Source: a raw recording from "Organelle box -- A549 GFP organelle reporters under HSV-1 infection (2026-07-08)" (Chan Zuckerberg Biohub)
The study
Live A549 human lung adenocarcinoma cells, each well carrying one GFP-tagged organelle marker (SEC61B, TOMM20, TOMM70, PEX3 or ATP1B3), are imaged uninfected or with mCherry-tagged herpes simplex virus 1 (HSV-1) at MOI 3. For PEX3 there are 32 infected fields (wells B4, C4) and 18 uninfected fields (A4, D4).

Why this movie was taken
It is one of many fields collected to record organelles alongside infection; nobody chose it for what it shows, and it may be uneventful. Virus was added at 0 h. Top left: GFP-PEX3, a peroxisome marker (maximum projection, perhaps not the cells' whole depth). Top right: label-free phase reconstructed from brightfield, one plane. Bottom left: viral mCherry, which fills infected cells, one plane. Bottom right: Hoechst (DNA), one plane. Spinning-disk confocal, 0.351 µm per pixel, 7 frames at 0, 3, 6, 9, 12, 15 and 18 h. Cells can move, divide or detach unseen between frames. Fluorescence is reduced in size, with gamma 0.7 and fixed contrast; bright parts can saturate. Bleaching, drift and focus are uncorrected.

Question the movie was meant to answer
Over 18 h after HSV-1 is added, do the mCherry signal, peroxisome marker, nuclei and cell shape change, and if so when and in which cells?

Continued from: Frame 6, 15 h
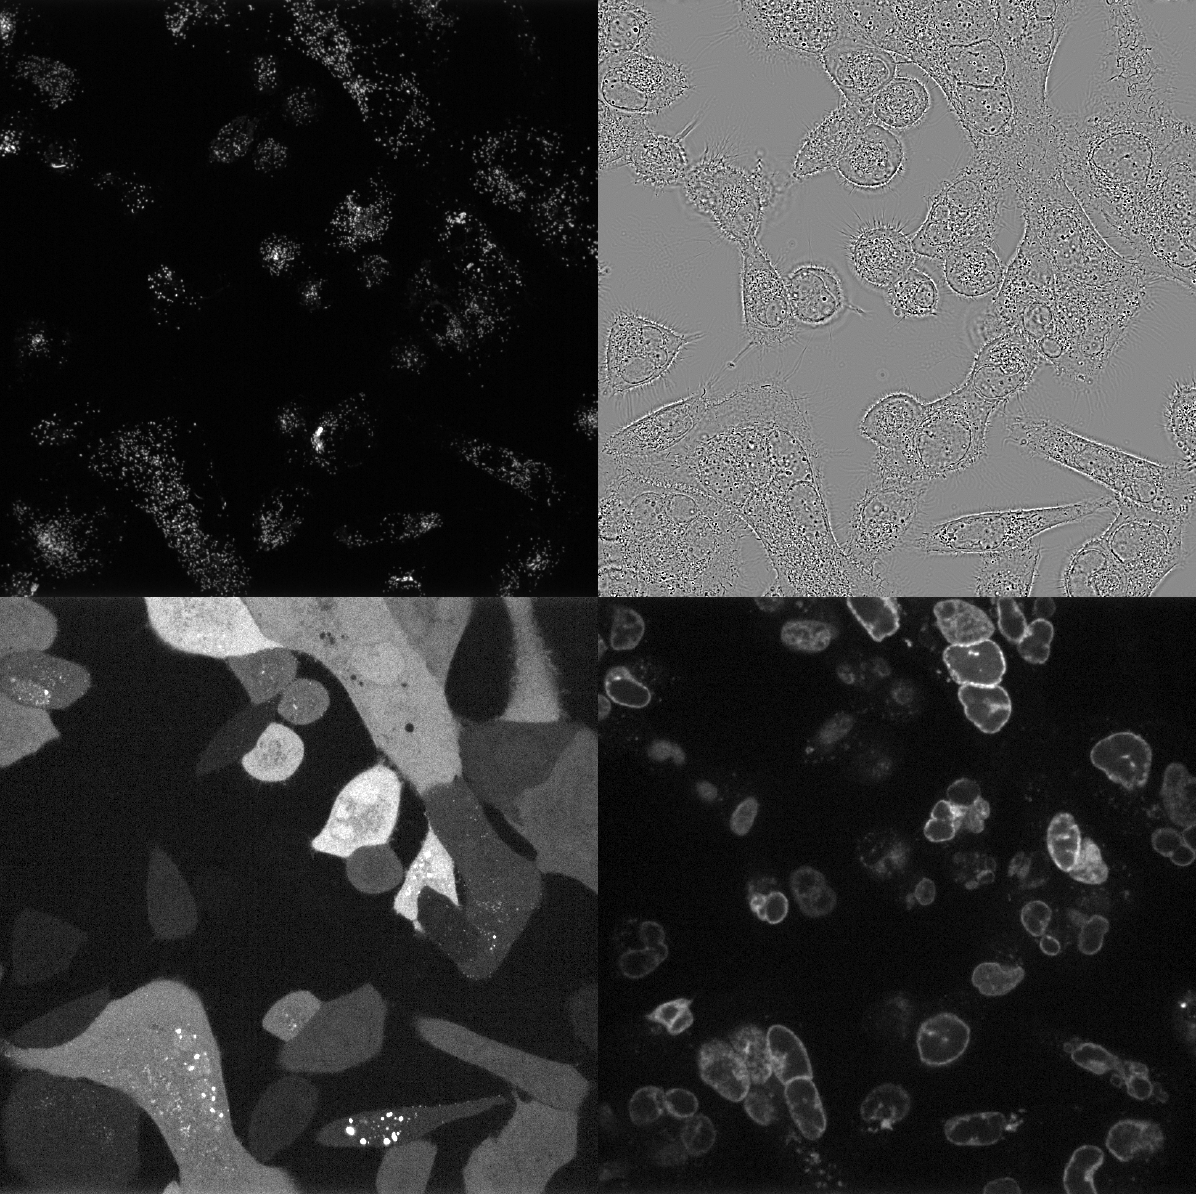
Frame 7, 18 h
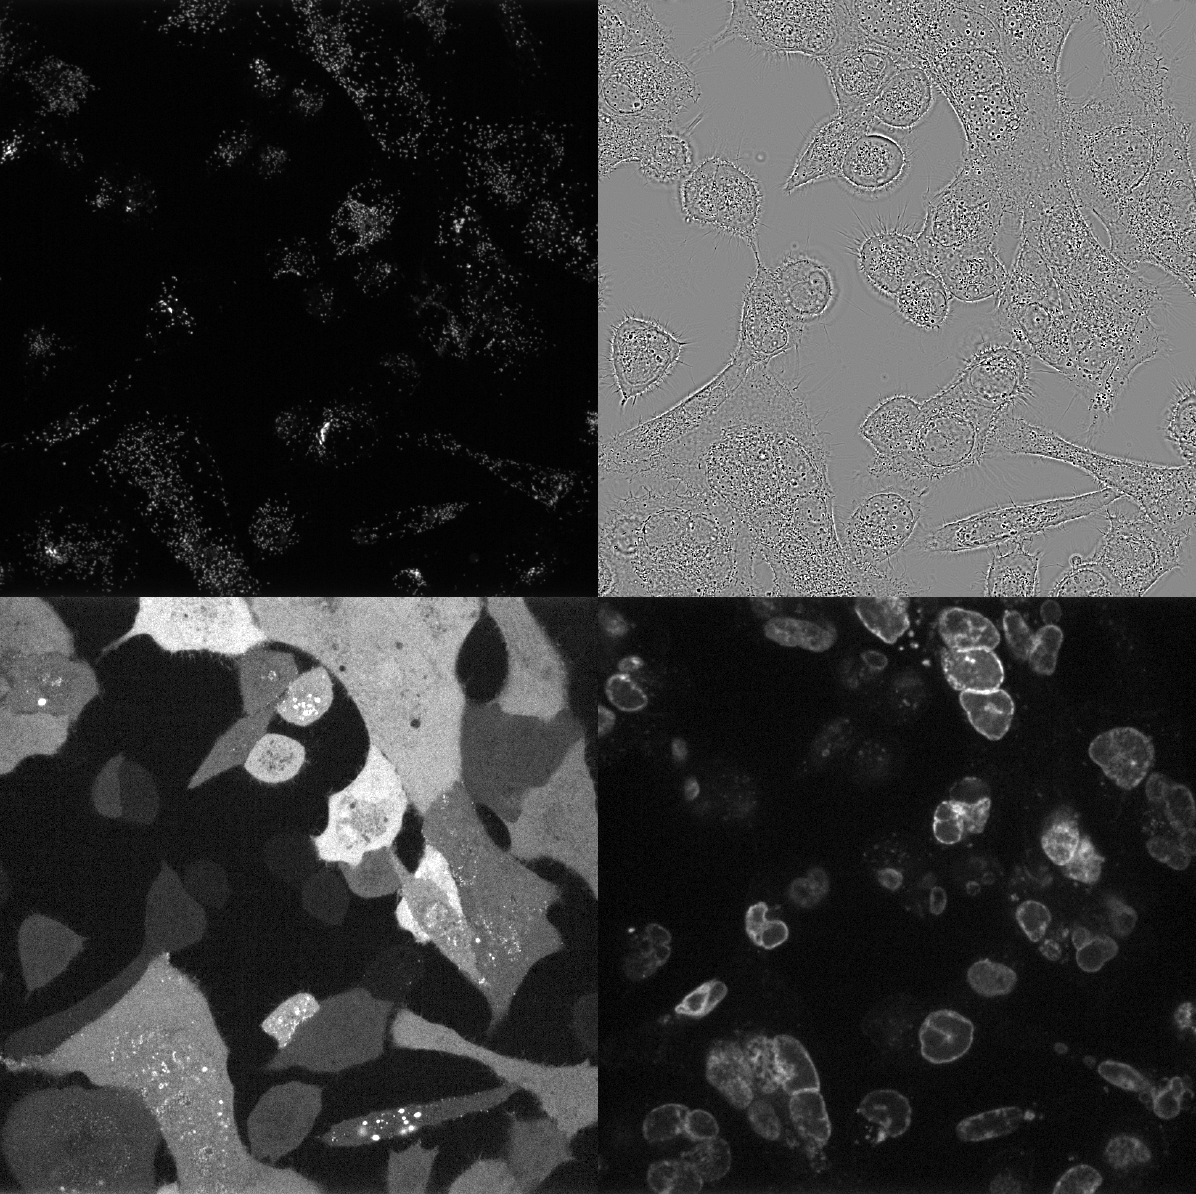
Viral gene expression is still rising, and the slowest cells are now joining in. The spiky pair left of the bright central cell and the rounded cells at upper left, at or close to background at 15 h, now show clear though faint mCherry. Most earlier positives have brightened, and a sharp step even divides two touching faint cells, so widespread fusion remains unsupported.

mCherry globules have become conspicuous in two small rounded cells as their overall signal rose, while those in the large lower-left cell are now smaller and more scattered. This suggests active vesicle traffic or turnover, probably lysosomal, though aggregates are possible. The large top cell looks more granular, perhaps from vacuoles or lipid droplets.

Many nuclei remain DNA-rimmed. Most cells stay attached, some extending spiky or tapered edges, so 18 h brings no general lysis. Uninfected layers have by now closed almost completely and gained cells, whereas this one has gaps over about a fifth of the field and no gain in nuclei: infection has halted its growth.

Peroxisomes remain punctate but dimmer, and the field's PEX3 signal is less than half its 0 h level. Even the large lower-left cell, which stayed flat at nearly constant area, has lost about 30% since 9 h, so rounding alone cannot explain it. Puncta also dim somewhat in uninfected cells, so bleaching or dilution contributes, but total PEX3 there is maintained or higher.

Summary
HSV-1 delivers its genome to the nucleus, expresses its genes there and replicates its DNA in compartments that displace host chromatin. At 0–6 h no A549 cell showed clear mCherry, with only a trace in one cell at 6 h, although cells were already retracting. Some nuclei were multilobed at 0 h, as in uninfected wells, and other cells looked newly divided. About ten cells were positive at 9 h. Brightness and the number of positive cells then rose through 12 and 15 h, with slow cells still turning faintly positive at 18 h. This staggering probably reflects differences in viral dose and in how fast each infection advanced.

Chromatin rims around darker interiors appeared in a few nuclei at 9 h and in many by 15–18 h, including in dim cells. These interiors are probably viral replication compartments, though nothing labels them directly. Gaps grew from about 3% of the field at 6 h to a fifth by 12 h; some cells stayed round while others remained flat or re-spread, and most were still attached at 18 h. Peroxisomes stayed punctate, but PEX3 signal fell from 6 h on to less than half.

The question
Yes, for all four, with limits on cause. mCherry is absent or barely detectable at 0–6 h, clear in some cells at 9 h, and much brighter and more widespread by 15–18 h; another infected field was already positive at 6 h. Nuclei gain DNA rims from 9 h, including in faint cells; none were seen in an uninfected field at 18 h. Cells retract from 6 h, before clear mCherry, whereas in three uninfected fields they spread, multiply and close their gaps, so retraction and halted growth go with infection even though reporter level does not predict shape. PEX3 signal over the field falls about 55% by 18 h here and 58–65% in two other infected fields, but ends 5–55% above its start in the uninfected ones. Counted per nucleus, the loss is roughly 40–60% against 16–32%, so bleaching or dilution explains only part. Host shutoff (PMC7925104) is a plausible cause, untested here. Single planes, possible losses of depth in rounded cells and 3 h gaps limit cell-by-cell timing.

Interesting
1. The large top and lower-left cells each enclose several nuclei within continuous mCherry from 9 h, where nuclei at 6 h seemed to lie in separate cells. Another infected field has a large cell with even more. Local fusion is therefore my leading guess, at moderate confidence, despite sharp borders elsewhere; binucleate uninfected cells and one four-nucleus cell at 0 h show that earlier failed division also contributes. Frequent imaging with a membrane marker, or mixing differently labelled cells, would distinguish them.

2. Peroxisome marker falls although other work reports that HSV-1 increases peroxisome biogenesis (PMC9366835). The tagged PEX3 may fade through host shutoff while peroxisomes themselves persist, or A549 cells may differ; confidence in either is low. Endogenous PMP70 or catalase staining and a virus lacking the shutoff protein would test this.

3. mCherry globules do not track total signal: the dim bottom spindle cell has some of the brightest. They probably reflect lysosomal or autophagic accumulation of a degradation-resistant protein, with aggregation as the alternative; confidence is moderate. LAMP1 or LC3 co-imaging and bafilomycin would test this.

4. One exceptionally bright, elongated PEX3 cluster persists from 6 to 18 h in what appears to be the same cell. It precedes that cell's mCherry, and similar clusters occur in an uninfected field, so infection need not cause it; PEX3 overexpression or peroxisome clustering are guesses.

